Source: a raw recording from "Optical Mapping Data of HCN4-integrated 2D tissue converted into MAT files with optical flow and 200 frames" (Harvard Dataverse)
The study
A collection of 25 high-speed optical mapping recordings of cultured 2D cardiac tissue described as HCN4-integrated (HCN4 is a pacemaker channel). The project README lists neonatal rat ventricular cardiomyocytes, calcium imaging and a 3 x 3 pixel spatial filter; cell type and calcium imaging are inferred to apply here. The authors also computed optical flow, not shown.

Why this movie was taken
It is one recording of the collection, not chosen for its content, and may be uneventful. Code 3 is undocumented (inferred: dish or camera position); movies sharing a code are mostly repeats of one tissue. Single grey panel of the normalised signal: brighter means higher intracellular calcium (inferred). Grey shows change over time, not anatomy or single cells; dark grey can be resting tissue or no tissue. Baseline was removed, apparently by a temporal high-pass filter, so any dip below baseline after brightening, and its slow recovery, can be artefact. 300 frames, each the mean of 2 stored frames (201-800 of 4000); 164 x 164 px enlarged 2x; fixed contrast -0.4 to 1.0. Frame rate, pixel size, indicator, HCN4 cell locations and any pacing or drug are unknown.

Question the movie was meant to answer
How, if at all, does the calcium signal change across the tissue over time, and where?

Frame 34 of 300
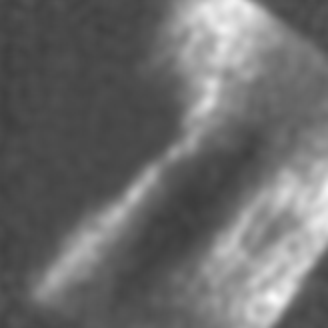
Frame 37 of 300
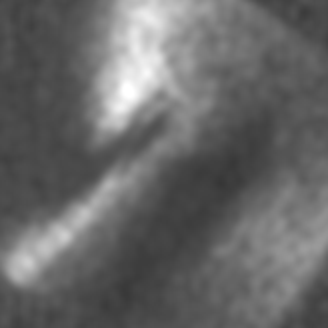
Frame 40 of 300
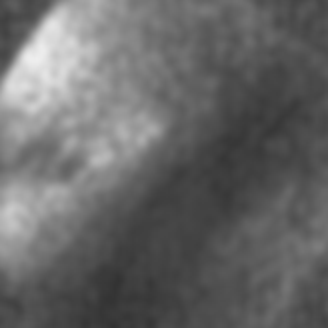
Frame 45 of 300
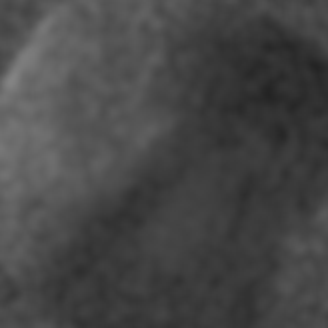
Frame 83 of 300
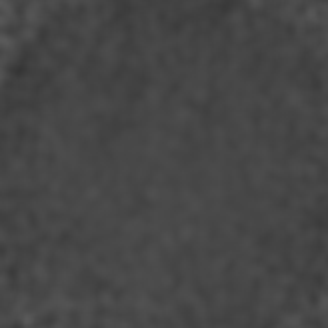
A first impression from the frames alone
Weak, slow core surrounds the focus, and excitation leaves mainly through its two ends, loosely like a sinoatrial node. Seen: in every beat calcium starts weakly in a small patch and spreads as a thin elongated ring with slow flanks (frames 18-26, 94-103, 180-188, 257-265). The ends reach outer tissue first. The lower right is then excited largely from the border and lower edge back toward the focus, and the upper left gets its fast tongue from the upper-right end. Signal and speed both rise outside the strip. Known: sinoatrial nodes drive atrium from a weakly coupled core, often through preferred exits. Inference: the strip could be a poorly coupled or phenotypically different domain, perhaps HCN4-rich, rather than only anisotropic tissue around a point. Plain anisotropy with weakly responding or sparse cells, or normalisation, could also explain it.

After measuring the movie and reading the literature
A weak, slow patch surrounds the beat's origin
In what is probably one sheet of cultured heart tissue, every analysed beat starts inside the same elongated patch, where the calcium signal is about four to five times weaker and travels several times more slowly, but why that patch differs was not tested.

The tests that would settle the cause cannot be run here: border pacing, HCN4 and connexin-43 staining, cell density, raw fluorescence and a second dish. What follows concerns four recordings that are probably one tissue.

In 4 of 4 beats of recording 1228, calcium starts at one spot and spreads as a thin ellipse at about 50 degrees. The core signal is 0.15, against 0.71-0.77 outside, and the wave moves there at 1-3 px/frame, against 8-22 in strong tissue. Both axial ends fire about 9 frames after the focus, the lower right at 17 and the upper left at 22. The slow lower-right flank meets excitation coming from the border. The first reader's observation is confirmed.

Does the patch differ as tissue? Anisotropy is about 2-3 fold at every amplitude, and within any direction speed rises several-fold with signal. The patch keeps its place in 3 of 3 other recordings. A toy homogeneous sheet shows no such gradient; one with a poorly coupled core does along the fibres, but not across them. Against this, distance from the focus predicts speed nearly as well as amplitude in 1228, and the direction-reversal test in 1209 gives only 0.36 and hardly samples the inner core.

Could processing have made it? Per-pixel scaling is excluded by near-uniform noise. Pair-averaging costs little. Spatial filtering and blur can remove 15-35% of the peak of a slow, thin wave, so they inflate the amplitude-speed relation, but the area under the transient is still 3-6 times smaller in the core. High-pass filtering makes the later dips unsafe, and they are not used. The 600-frame excerpt limits the counts.

Exit behaviour varies. Two-ended exit occurs in 11 of 11 timed beats of 1228, 1216 and 1220, with a delay of 5-10 frames. In 1209, 3 of 3 beats creep through the core and leave first at the upper right after 32-33 frames. The returning wave reaches the core's edge at 81, 169 and 257, and the next core signal appears 17-21 frames later, about 12 px further in. Activity fills all but 10 of 88 frames. Re-entry is possible, but the step is unbridged and a regular focus would give the same timing.

The sinoatrial likeness is functional: slow weak core, early ends, variable exit delay. Sparse myocytes, low connexin, low excitability or HCN4-rich cells would look alike, and exits at the ends follow from anisotropy.

The record reports none of this and no paper was found. The nearest opened paper is PMC6981137, showing slow conduction and shifting exits in the human node; local slowing in rat monolayers is in PMC5644204. What is left as new is the pattern in this cultured sheet: a new case of a known kind.

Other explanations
1. Plain anisotropy plus curvature at a point: about 10%. For: the strip follows the fast axis, and distance predicts speed well in main. Against: several-fold speed change within direction bins, and 1209.
2. Normalisation, illumination, dye or spatial blur as the sole cause of the weak signal: about 8%. For: blur can remove 15-35% of peak in the slowest flanks; F0 was not deposited. Against: the area ratio is still 3-6x, noise is near uniform, and blur does not slow the wave.
3. Sparse or thin myocytes, or non-myocyte admixture, without a pacemaker phenotype: about 45%; a version of the best explanation that cannot be separated here.
4. HCN4-rich or node-like domain: about 20%. For: the start always lies inside the patch. Against: nothing measures HCN4, and ordinary rat cultures also beat from foci.
5. For 1209 only, re-entry through the core: about 35%. For: activity creeps from lower left to upper right for about 40 frames, exits, circles back and reaches (120,72) at 81, 169, 257; the next core signal is at (118,84) at 98, 186, 278, in 3 of 3 cycles. Reproducible activity fills all but 10 of 88 frames. Against: the 17-21 frame step over about 12 px is not bridged by signal; the step varies; s=-20 and s=-10 peak inconsistently; (106,91), the usual focus, has the stronger signal; fixed timing would also follow from a regular focus. 1216 and 1220 have gaps of 40 and 45 frames. Main's printed gap is only 19, broken by stray pixels; its histogram is near zero between beats.

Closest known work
Nearest opened: PMC6981137 (passages): human sinoatrial node mapping with slow intranodal conduction, preferred exits, drug-induced exit shifts, exit block and re-entry. Same: slow core, preferred exit that can change. Differs: intact human node, drugs given. Left as new: only that such a pattern appears in this cultured HCN4-integrated sheet.
PMC4244803 (passages): review of node source-sink balance, low coupling, centre-to-periphery gradients and exit pathways; no cultured sheet.
PMC5644204 (passages): locally seeded progenitor cells slow conduction in neonatal rat monolayers (5.6 against 13.4 cm/s). Close for local slowing; electrodes, no HCN4 patch.
PMC4452796 (passages): calcium mapping of spontaneous foci in neonatal rat monolayers; discusses density, connexin and curvature.
PMC5877903 (passages): in silico anisotropic pacemaker monolayers; no weak slow domain measured.
PMC5119821 (passages): simulated fibrotic patch with slow conduction, micro-reentry and ectopic pacemaker; close to the 1209 re-entry reading; model only.
PMC5584965, PMC9703096, PMC10760897 (search openings only): node exit-pathway models.

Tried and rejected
- Per-pixel normalisation as cause of the weak core: rejected by the noise map.
- Blur and frame averaging as sole cause: one extra movie-frame mean keeps 95% and two keep 90%; blur removes part of the peak in the slowest flanks but leaves the 3-6x area ratio.
- The noise autocorrelation in a check (0.57 at 8 px) is dominated by large-scale drift and does not give the optical blur, so the true blur width is unknown.
- Distance from focus alone: not rejected in main, poorer in 1209.
- Fixed-threshold count of active pixels: dominated by noise and drift, replaced by a reproducibility test, whose main gap value is spoiled by stray pixels.
- Earliest-pixel list in a check and slope maxima in a check are often edge noise and are not used.
- Literature on re-entry mistaken for a focus: search refused, quota spent.

